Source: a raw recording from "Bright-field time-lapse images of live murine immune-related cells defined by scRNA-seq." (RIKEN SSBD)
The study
The depositors filmed single live mouse cells, then isolated each with an automated cell picker and profiled it by single-cell RNA sequencing, which gave its type. One set covers three cell lines (T cell, leukemia, hematopoietic progenitor), the other primary blood mononuclear cells.

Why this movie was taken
It is one of many recordings made to pair a live cell's appearance with its sequenced identity; it was not chosen for any event. This cell was assigned to the hematopoietic progenitor line; the lines were imaged as a mixture (inferred from the file name). Greyscale bright field, 20x, one focal plane, no fluorescent marker: brightness is optical contrast and depends on focus. 30 frames, 1 min apart, 0 to 29 min. Single panel, 32 x 32 µm, enlarged 4x from 100 x 100 px (0.08 µm per pixel as shown; true sampling 0.32 µm), fixed contrast, no frames dropped or averaged. The crop appears re-centred on the cell (inferred), so travel cannot be measured and background objects may shift. Any other cell in view is of unknown type. No treatment or stimulus is recorded; medium, temperature and substrate are unknown.

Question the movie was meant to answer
No specific question is recorded; what do this cell's outline, size and internal texture look like over 29 min, and do they change?

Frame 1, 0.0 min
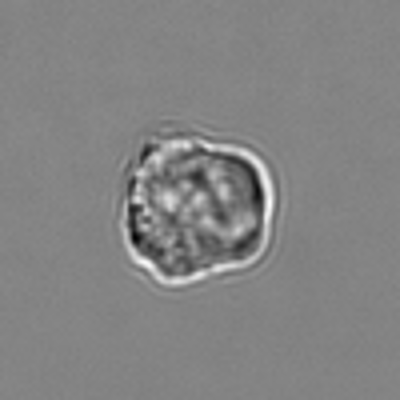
This is a single mouse cell from a haematopoietic progenitor line, an identity assigned later by its transcriptome. Such cells generally have a large nucleus within a relatively thin shell of cytoplasm holding mitochondria, vesicles and granules. Beneath the membrane, an actomyosin cortex sets the tension: where it contracts, the surface rounds up or draws in, and where it weakens or actin polymerises outward, the surface bulges or ruffles. The recording asks how far outline, size and internal texture change over half an hour without a recorded stimulus.

At the start the cell is about 11–12 µm across and compact, but not a relaxed sphere. One flank is smoothly rounded, the opposite flank is uneven and beaded, and a broad lobe beside a shallow indentation shows that cortical tension or protrusion differs around the perimeter. The beaded margin could be small ruffles, blebs or peripheral vesicles; one focal plane cannot separate these. The interior is coarsely mottled, probably combining nuclear structure with organelles, and no nuclear boundary can be traced confidently. The continuous margin and textured, unswollen body suggest an intact cell, probably alive, although without a viability marker a stressed cell with early blebbing remains possible. No cleavage furrow is evident.

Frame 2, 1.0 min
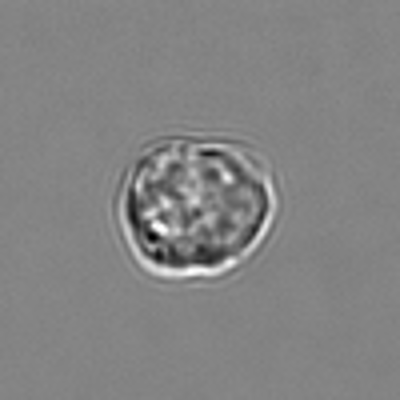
The cell is remodelling its cortex within a minute: the broad lobe has drawn in, the indentation beside it has largely filled out, and the beaded flank has become smoother. The opposite flank, previously rounded, now narrows to a blunt corner next to a flattened, fainter stretch of margin. Local actomyosin contraction would pull in the lobe while cytoplasm shifts elsewhere, so cortical tension is probably being redistributed rather than simply relaxing. The fast smoothing favours ruffles or blebs over fixed surface structures, but rolling of a loosely attached cell could also bring a different profile into view.

The body is only slightly shorter in one direction, about 11 µm, which need not mean volume loss because height is unseen. Its internal mottling has rearranged, and a sharp bright-and-dark pair now lies near the margin, perhaps a refractile vesicle or granule that moved or came into focus. The outline remains continuous, with no sign of swelling or rupture.

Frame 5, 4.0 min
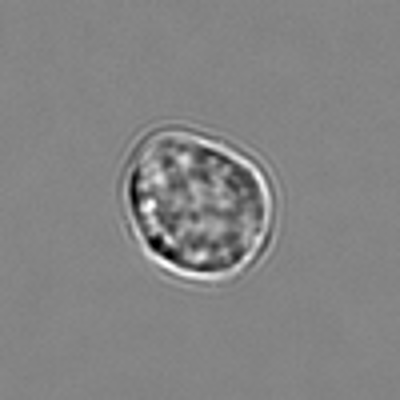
The cell is still reshaping its cortex minute by minute, without settling on a lasting protrusion or polarity. It first became rounder, with the beaded texture returning along one flank. A minute later that flank carried a smooth, pale, shallow cap, while straight facets and a slight indentation formed elsewhere. Now the cell is a smooth oval, about 12 by 10.5 µm, with one flattened side.

Beads that come and go this fast fit small blebs or ruffles better than fixed surface structures. The pale cap could be a broad bleb or thin actin-rich edge that organelles had not yet entered; mottled cytoplasm now reaches closer to that margin. Facets probably mark local cortical contraction.

Dark, refractile bodies, probably granules or vesicles, faded and then reappeared near the same margin. Their recurrence weakens rolling as the sole explanation, although focus and small rotations may contribute. The similar overall size and unbroken outline give no sign of swelling or lysis.

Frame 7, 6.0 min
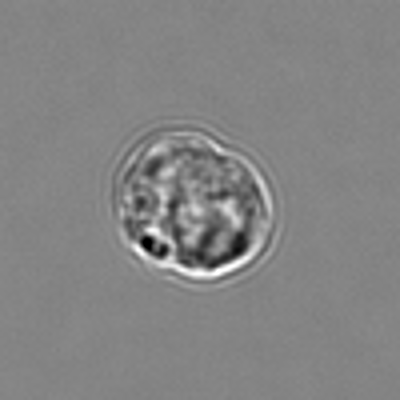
The cell is drawing in its cortex at two places while bulging between them, so its uneven tension now shows as notches rather than facets. It first became a rounder polygon with a slightly beaded flank. Within the next minute, the flattened side developed a shallow indentation, and a fainter one appeared beside the dark granules on the nearly opposite margin. Local actomyosin contraction could cause both, pushing cytoplasm into the neighbouring lobes. The notches are too shallow and recent to call a cleavage furrow.

The paired dark bodies have kept to the same stretch of margin for three frames and now look more discrete, which argues against substantial rolling here. The interior also appears divided: a rounded, mottled region, possibly the nucleus, lies beside a zone of separate vesicle-like bodies, although a focus change could sharpen this contrast. A pale rim on the nucleus-like side may be a new shallow bleb or ruffle. The profile is slightly broader, about 12 by 11.5 µm, more consistent with flattening or shape change than demonstrable swelling.

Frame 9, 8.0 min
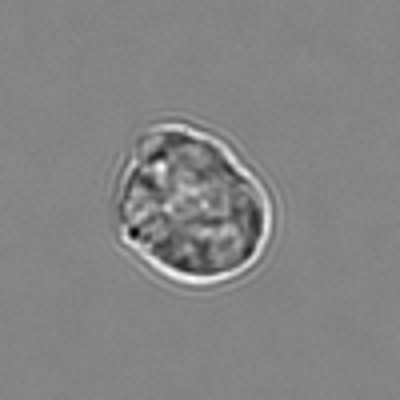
The cell is drawing out from its rounded profile into a lopsided one, with one contracted flank outlasting the other. The notch beside the granules had become shallower by 7 min and is now a straight edge ending in a blunt corner. The nearly opposite indentation persists as a broader, shallow concavity. The two notches have not deepened together, which further weakens the case for a cleavage furrow; unequal, shifting cortical tension fits better.

Between these flanks, a small pale lobe now bulges out, separated from the neighbouring margin by a new nick. It was not distinct a minute earlier and appears poor in organelles, so it is probably a bleb or young ruffle. The profile has lengthened to about 13 by 11 µm, with no clear evidence of volume gain.

One dark granule now sits in the blunt corner while its partner has faded, probably through movement or a focus change. The nucleus-like region is also less distinct, so its identity remains tentative.

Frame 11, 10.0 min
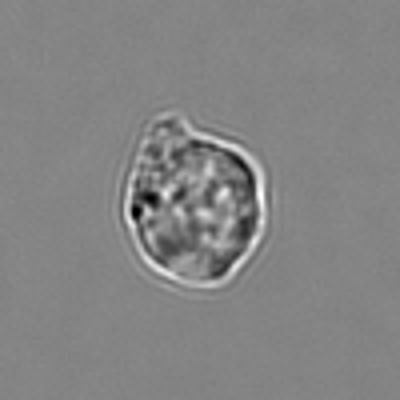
The cell is pushing out a blunt protrusion, its most pronounced so far, after first rounding up. By 9 min the persistent concavity had filled out, the small lobe and its nick had merged into a broader curve, and a slight step had appeared in the margin nearby. By 10 min a lobe projects roughly 1.5–2 µm near that step, with a sharp notch at its shoulder, making the profile about 14 by 11.5 µm.

Its base and much of its interior are finely mottled, so organelle-bearing cytoplasm has probably flowed into it. Cortical contraction could drive that flow through a weak patch, or actin polymerisation could push the edge outward; a one-minute interval cannot separate these.

Two dark granules are again distinct on the same side as the lobe, beside a rounded, coarsely textured region that may be the nucleus. This layout suggests a granule-rich cytoplasmic side, but one protrusion does not establish migratory polarity.

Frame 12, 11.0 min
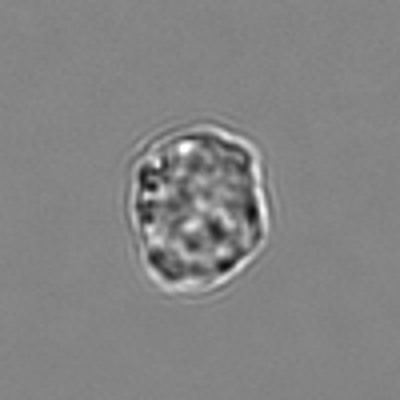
The cell has taken its blunt protrusion back within a minute, so the lobe was a brief excursion rather than the start of a lasting leading edge. Its tip and shoulder notch are gone, and a broad, faint-edged curve now spans that region; a slight dent farther along the margin leaves open whether the lobe retracted outright or partly spread sideways. In other cells, blebs retract on this timescale as actin and myosin reassemble beneath the membrane, but a collapsing actin-driven lobe could look similar.

The rest of the cortex has become more angular, with straighter flanks and blunt corners that probably reflect uneven tension. The profile is about 13.5 by 11 µm, with no sign of swelling or rupture.

The two prominent granules have given way to several smaller dark bodies along the same flank, and a bright, refractile body has appeared near the former lobe. Backflow of cytoplasm could have rearranged them, though changing focus is an alternative. The nucleus-like region is no longer distinct.

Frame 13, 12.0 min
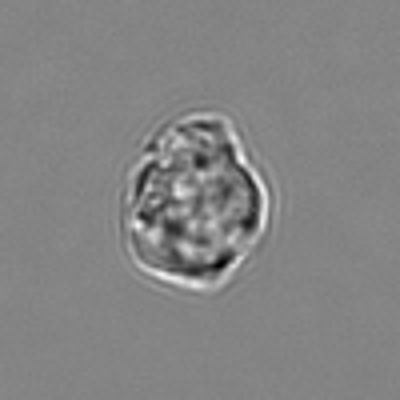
The cell is protruding again, now as a broad cap set off from a rounded main body by a notch on one flank and a shallow concavity on the other. The cap rises about 3 µm and lies close to where the last lobe withdrew. The lobe may therefore have been one pulse from a recurrently active stretch of cortex, not the isolated excursion my last note implied, although rotation makes the match uncertain.

Fine, streaky texture fills much of the cap and a dark granule sits near its base, so cytoplasm has probably entered while the coarser contents, perhaps including the nucleus, stayed behind. Contraction at the shoulders or flanks could drive that flow, with actin assembly a possible contributor.

The opposite end has sharpened into a blunt corner, making the cell transiently front–back asymmetric, but not demonstrably migratory. The uneven shoulders and recent lobe make early division unlikely. The profile, about 14 by 11.5 µm, remains unbroken.

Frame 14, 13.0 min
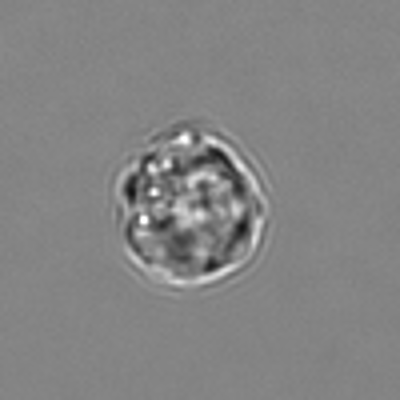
The cell has withdrawn its second lobe as quickly as the first, rounding up from about 14 by 11.5 µm to roughly 12 by 12 µm. Two protrusion–retraction excursions in four minutes support a repeatedly active cortex, although one-minute sampling may miss faster cycles. The pointed opposite end has also rounded off, so the front–back asymmetry was transient. Reassembly of contractile cortex beneath a bleb, or collapse of an actin-driven lobe, could explain the retraction.

Activity now shows as a small bulge on one flank, bounded by a nick, and a slight corner on the opposite flank. Several compact, refractile bodies lie along the bulging flank and up to the former cap's margin, while the dark granule at the cap's base is no longer distinct. Backflow may have gathered vesicles or lipid droplets there, but a focus shift can turn dark granules bright, so new bodies need not have formed. The outline gives no sign of lysis.

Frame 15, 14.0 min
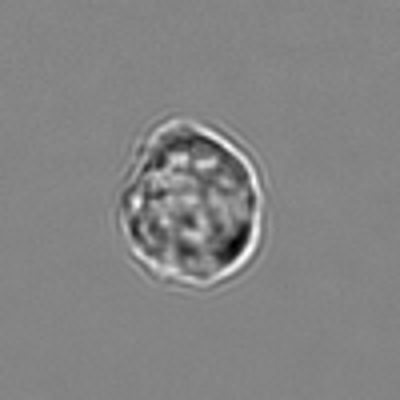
The cell is drawing out again, lengthening from about 12 by 12 µm to 13 by 11 µm, with a blunt dome where the earlier cap withdrew. This is probably a weaker third pulse from the same active stretch, since it has no notched shoulders on both sides and merges smoothly with the opposite flank. The small side bulge and its nick have gone, leaving a slightly drawn-in flank beneath the dome. Contraction there could have pushed cytoplasm into the dome, although actin assembly or a slight rotation could give a similar profile.

Most of the compact refractile bodies seen a minute ago are no longer distinct. One remains near the flank, and two broader bright patches lie beneath the dome. Such rapid loss favours movement or a focus shift over organelle turnover. Opposite the dome, separate dark patches have given way to a dark crescent inside the margin, perhaps crowded cytoplasm or a steeper cell edge. The outline remains unbroken.

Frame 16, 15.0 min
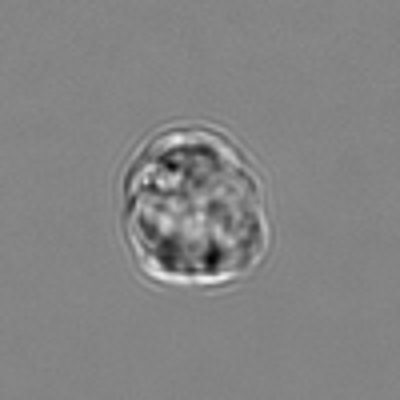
The cell has spread its blunt dome into a low, broad cap rather than snapping it back, shortening from about 13 by 11 µm to 12.5 by 11.5 µm. The drawn-in flank below the dome has filled out, so contraction there has probably eased and let cytoplasm move sideways. The cap now has a pale rim roughly 1 µm deep, with a dark arc separating it from the mottled interior. A similar double contour continues down the filled-out flank. This could be a shallow bleb or thin actin-rich margin that organelles have not entered, although a focus shift could also widen the edge.

Tension has apparently moved elsewhere: the pointed opposite end is now flattened, and a slight waist on the other flank sits above a low bulge. The dark crescent is gone and two dark patches lie inside the flattened end, while small refractile bodies cluster beside the cap. Such a wholesale change in texture could include some cell rotation. The outline remains continuous.

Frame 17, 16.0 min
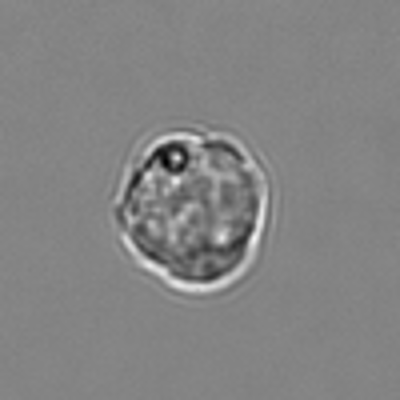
The cell has shifted its outward push to the opposite end: the cap and its pale rim have collapsed into a lower margin with a small nick, while the flattened end now bulges as a broad, rounded lobe. A step marks one shoulder of this lobe, and a dark arc partly separates its mottled contents from the main body. The arc could be old cortex left beneath a bleb, or simply crowded organelles. Activity at this end weakens the idea of one dominant active stretch. The interior mottling roughly keeps its orientation across this minute, so a half-turn that merely exchanged the two ends is unlikely.

A ring-like body about 2 µm across, dark with a bright centre, now stands out beneath the former cap, near an earlier dark granule. It is probably a vacuole, large vesicle or lipid droplet; a macropinosome is possible, but no engulfment was seen. The edge is crisper all round, so a focus shift may have revealed it rather than the cell forming it. At about 12.5 by 11.5 µm, the cell shows no clear swelling.

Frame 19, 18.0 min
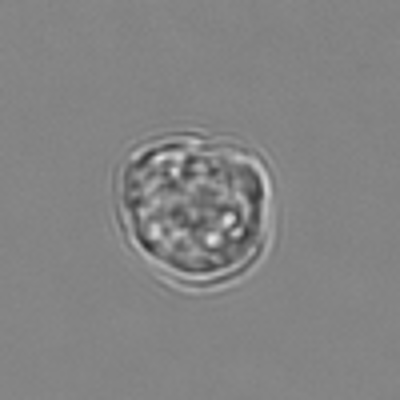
The cell is folding its latest lobe back into the main body and becoming squatter, without replacing it with another distinct protrusion. By 17 min the lobe's shoulder step was less marked and the dark arc at its base had gone, as expected if a bleb's cortex had reassembled or crowded organelles had dispersed. The opposite margin became uneven, with a shallow dip between two corners. By 18 min this dip separates two broad shoulders, so cortical contraction may be lasting longer here, in a profile of about 12 by 11.5 µm.

The ring-like body vanished within a minute. Small refractile bodies then appeared beneath the dip, and three brighter ones now lie near the opposite end. Rotation or focus change explains this better than vesicle formation and loss. A double contour now follows much of the perimeter, so the pale rim I read at 15 min as an organelle-free margin may have been largely defocus. The outline remains unbroken.

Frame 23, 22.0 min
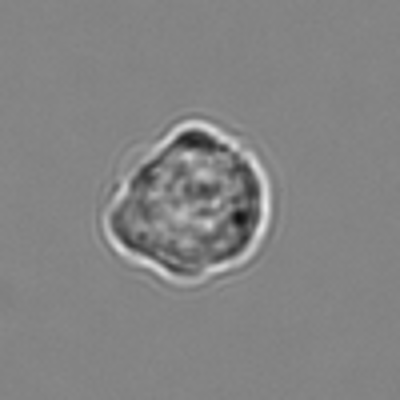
The cell has gone from a smooth, compact shape to several simultaneous bulges. The dip seen at 18 min filled out within a minute, leaving an oval of about 12.5 by 11 µm, so the longer-lasting contraction I suggested there did not hold. Blunt corners at 20 min gave way to a rounder, skewed profile at 21 min. By 22 min two broad lobes and a smaller bulge project between straight or slightly concave flanks, spanning about 13 µm each way. Several cortical regions are probably contracting at once, pushing cytoplasm into weaker stretches, though actin assembly could contribute. One lobe holds dark material that may be crowded cytoplasm.

The cell also probably turned in place. Between 20 and 21 min the dark granule on one flank, the darker zone beside it and the blunt corner opposite all shifted the same way round the cell, the granule by about 35°, or nearly 3 µm. A smaller turn the same way probably followed by 22 min. A loosely attached body could swivel like this as its cortex contracts, so not every change of outline here is remodelling. The new lobes are, because turning alone cannot make an oval cell bulge. The crisper rim suggests refocusing as well. The outline remains unbroken.

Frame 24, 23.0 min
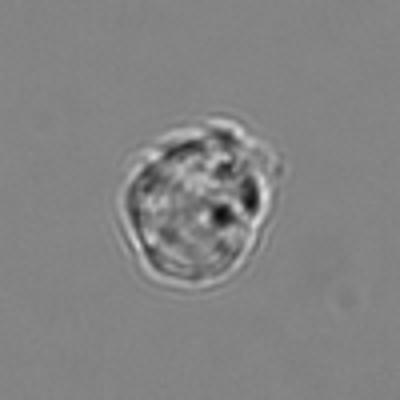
The cell has withdrawn its several bulges and concentrated its surface activity at one end. The side lobe and the smaller bulge opposite the former dip are gone, leaving that half smoothly rounded. The lobe with dark contents has broken into short, stepped, overlapping edges, with a faint, thin fringe beside it. These could be ruffles or small blebs at different heights, formed as tension rose over the rounded half and cytoplasm shifted toward the active end. The profile is about 13.5 by 11.5 µm, narrower than before.

Where one dark granule lay a minute ago, two dark bodies now stand: an elongated one against the margin and a rounder one about 2 µm further in. The outer one is closer to the earlier granule's position, so the inner one may have newly come into focus or been carried inward. A bright line runs inward between them from a slight nick, possibly a membrane fold or the edge of a bleb holding the outer body. Refocusing or rotation could also have revealed it. The faint fringe makes the boundary harder to trace there, but the body shows no collapse or swelling that would indicate lysis.

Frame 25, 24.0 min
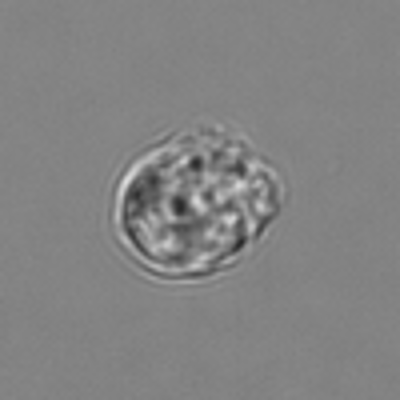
The cell is pushing a distinct lobe out of its active side, just beyond the nick seen a minute ago, while its smooth half stays rounded. The lobe projects about 2 µm over a broad base of roughly 5 µm, with a sharp notch on one shoulder and a pale line across its base. That line could be old cortex left across the base of a bleb, as the earlier inward line hinted, although an overlapping fold is still possible. Mottled contents suggest that cytoplasm has entered, probably driven by cortical contraction elsewhere.

The neighbouring stepped edges have given way to a faint, granular margin, perhaps thin ruffles or small blebs lying above or below focus. Its outline is hard to trace, so I cannot confirm an unbroken membrane there, but the body, about 13 by 12 µm, has not collapsed.

The elongated dark body is gone, and dark granules now lie nearer the cell's middle and beneath the faint margin. Whether any is one of the earlier pair is uncertain; such wholesale rearrangement could include rotation or refocusing.

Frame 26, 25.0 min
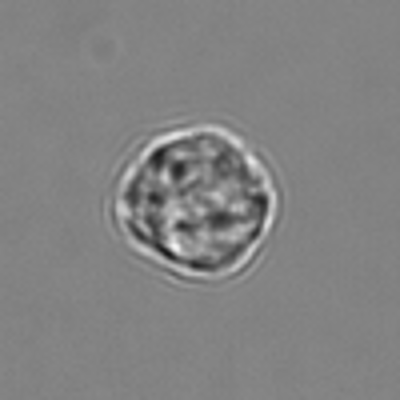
The cell has withdrawn its lobe and pulled its whole perimeter into a taut, polygonal outline. The lobe, its shoulder notch and the pale line across its base are all gone within a minute, leaving a smooth curve with only a slight nick farther along that side. Such rapid, complete recovery fits a bleb whose cortex has reassembled and contracted, though a folding ruffle remains possible. The formerly rounded half now has straight flanks meeting at blunt corners, so tension has probably risen there as the active side quietened.

The faint, granular margin has become a crisp, continuous rim. I could not confirm an unbroken membrane there a minute ago; an intact edge is now visible, making rupture unlikely. Refocusing may have sharpened the rim, but cannot alone explain the lost lobe.

The profile is about 12 by 12 µm, against 13 by 12 µm before, which need not mean volume loss. Dark granules now lie near the formerly smooth side, with darker patches across the middle; backflow, rotation or refocusing could explain this.

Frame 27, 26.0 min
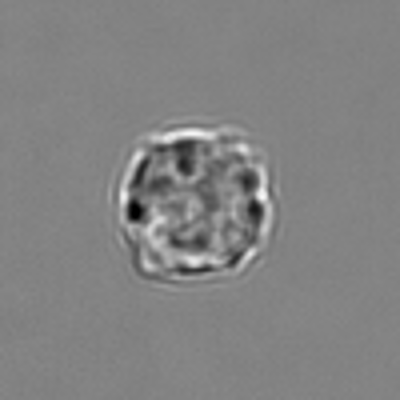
The cell has lost its taut outline within a minute and is forming small bulges at separate sites, so the tension I inferred at 25 min did not hold the whole perimeter. A shallow, mostly pale bulge, about 2 µm across and set off by a nick, now occupies a corner where the margin was a straight flank. It is probably a young bleb where cortex under tension weakened or detached, though a ruffle would look similar. Roughly opposite, around the slight nick seen earlier, the rim has broken into faint beads, probably tiny blebs or ruffles partly out of focus.

The body stays about 12 by 12 µm, arguing for local redistribution of cytoplasm rather than swelling.

Several dark bodies now sit against the margin, one especially dense and two flanking a bright spot, while the middle is paler and finely mottled. Granules may be crowded around a central nucleus, but no nuclear boundary is traceable, and refocusing or rotation could produce this arrangement.

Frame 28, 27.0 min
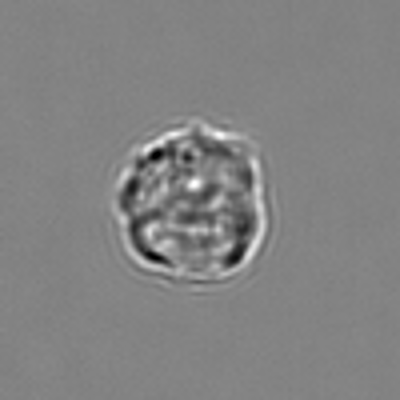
The cell has moved its surface activity again: the young, pale bulge is gone and that end is now smoothly rounded, while a broader, low shoulder swells from the neighbouring flank above a nick. The first bulge was probably a bleb pulled in as its cortex reassembled, with cytoplasm pushed into the next weak stretch. The new shoulder contains dark material, so it is not an organelle-free rim.

The faint beads seen a minute ago have largely merged into a smoother margin, and a small point, under 1 µm high, has risen between two straighter stretches. It could be a membrane fold or a ruffle tip, and is too small to call a protrusion.

Rotation could instead have carried both the bulge and the dense granule beside it around the edge. One dark body beneath the pointed margin lies within about 1 µm of its earlier place, but little else inside the cell can be matched with the previous minute, so turning or tilting cannot be excluded. A compact bright body has appeared near the middle, probably a vesicle or granule entering focus. At about 12 by 12.5 µm, with a continuous rim, the cell shows no sign of swelling or lysis.

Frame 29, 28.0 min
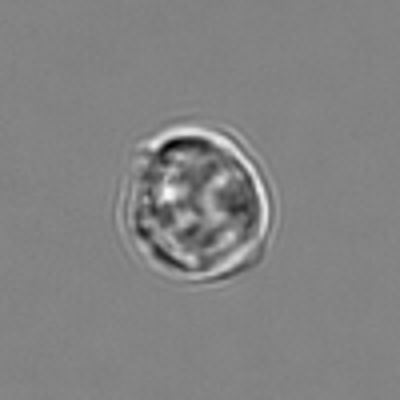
The cell has smoothed and rounded much of its cortex, leaving surface activity at two smaller sites. The small point and the low shoulder seen a minute ago are gone, and one continuous arc now spans the pointed end and the flank opposite the shoulder. Cortical contraction probably drew both in, as after earlier bulges.

Where the shoulder stood, the margin is faint and beaded, with a small stub at one end, perhaps remnants of the retracting membrane or ruffles out of focus. Across the cell, a thin, pale-textured wedge about 1 µm deep lies outside the bright rim. It could be a new bleb not yet entered by organelles, or a thin ruffle.

A dark crescent now underlies the smooth arc, from crowded cytoplasm, a steeper edge or refocusing. The compact bright body, if it is the same one, lies about 2.5 µm nearer the beaded side. The rest of the mottling cannot be matched with the previous minute, and the dark streak along the lower flank follows the rim, so it may be edge contrast rather than an organelle that could show whether the cell turned. Turning or tilting therefore remains possible. The main body, about 11 by 12 µm, shows no swelling or collapse.

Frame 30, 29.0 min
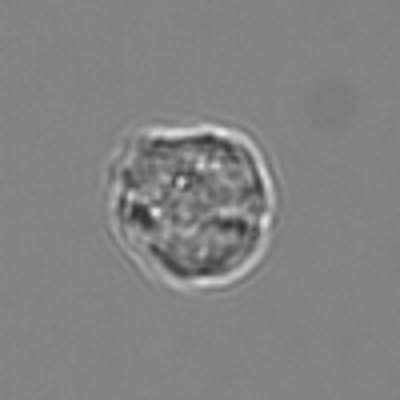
The cell ends the recording still remodelling its cortex, and it has broadened in the last minute from about 11 by 12 µm to 12.5–13 µm each way. The thin wedge outside the rim has been replaced by a fuller, rounded, mottled lobe, as expected if a young bleb filled with cytoplasm, though a refocused ruffle remains possible. A small nick with a bright spot bounds the lobe, and a dark band runs about 3 µm inward nearby, perhaps a membrane fold or crowded organelles. There is no matching notch opposite, so this is not convincing cleavage. The smooth arc has flattened and dipped slightly, probably as tension rose there, while the beaded side has broadened but stays faint and stepped.

The interior looks finer-grained, and a ring-like body about 1.5 µm across lies roughly 2 µm from the former bright body's place, possibly the same vesicle at a different focus.

This is the broadest profile of the recording, its projected area more than a tenth above the start. Flattening onto the substrate or a focus change could explain that, particularly as part of the gain lies along the faint flank, so it does not demonstrate swelling. Over 29 min the cell repeatedly changed shape without sustained polarity, division or lysis.

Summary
This haematopoietic-progenitor-line cell repeatedly remodelled its surface without adopting a lasting shape. Contraction of the actomyosin cortex probably raised pressure and pushed cytoplasm into weaker stretches. Recovery of the cortex would then draw each lobe back; in other cells blebs retract over 1–2 min (PMC4632591). Actin-driven ruffling could also contribute.

From 0 to 8 min the cell showed beaded margins, shifting facets and shallow notches. A blunt lobe stood out at 10 min and was gone at 11; a broad cap at 12 min was gone at 13. A weaker dome at 14 min spread into a low cap by 15, and the opposite end bulged at 16. After a smoother spell around 18–21 min, during which the body probably turned in place by about 35° between 20 and 21 min, several bulges formed at 22 min. A broad lobe with a notched shoulder appeared at 24 min and had gone by 25, when the outline became polygonal. Small bulges then shifted around the margin, and another lobe filled at 29 min as the profile broadened. A pair of granules held its place at 4–7 min, but over most later minutes the interior could not be matched from one frame to the next, through organelle movement, turning or focus change. Division and lysis were not seen.

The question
The movie answers this partly. The outline clearly changes: it is beaded on one flank at 0 min, lobed at 10, capped at 15, lobed beside a granular margin at 24, and mostly rounded but stepped on one flank at 29. Projected size changes modestly, from about 11–12 µm across at the start, to 14 by 11.5 µm at 10 and 12 min, and 12.5–13 µm each way at the end, the broadest profile of the recording and more than a tenth larger in area than the first. Whether that last gain would reverse is unknown, and part of it lies along a faint, poorly focused flank. Volume is unknown because height is unseen. The interior stays mottled, with varying dark granules, bright bodies and occasional rings, but one focal plane cannot separate organelle movement from refocusing or tilting. The nucleus was never confidently traced.

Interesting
1. Lobes at 10 and 12 min each vanished within a minute, followed by a weaker dome at 14 min. This could mean pulsed contraction or blebbing. I am confident of the reversals, but not of a rhythm at this sampling. Imaging membrane and F-actin every few seconds, with myosin II or Arp2/3 inhibition, would test it.

2. A smooth, rounded side often faced a beaded, lobed or granular side (0, 10, 24 and 29 min). This could reflect a loose polarity, with the nucleus filling the smooth side and weaker cortex around the cytoplasm-rich side. Because the cell can turn, the active side cannot be followed as one patch of cortex, so I have low confidence. Nuclear dye, phospho-ERM staining and 3D imaging would test it.

3. Ring-like bodies appeared at 16 min (about 2 µm) and 29 min (about 1.5 µm), possibly vacuoles, lipid droplets or macropinosomes. I am fairly sure they are refractile structures, but not of their identity; a small granule slightly out of focus can also show a bright centre and dark ring. Z-stacks with BODIPY, a lysosomal dye and fluorescent dextran could distinguish them.

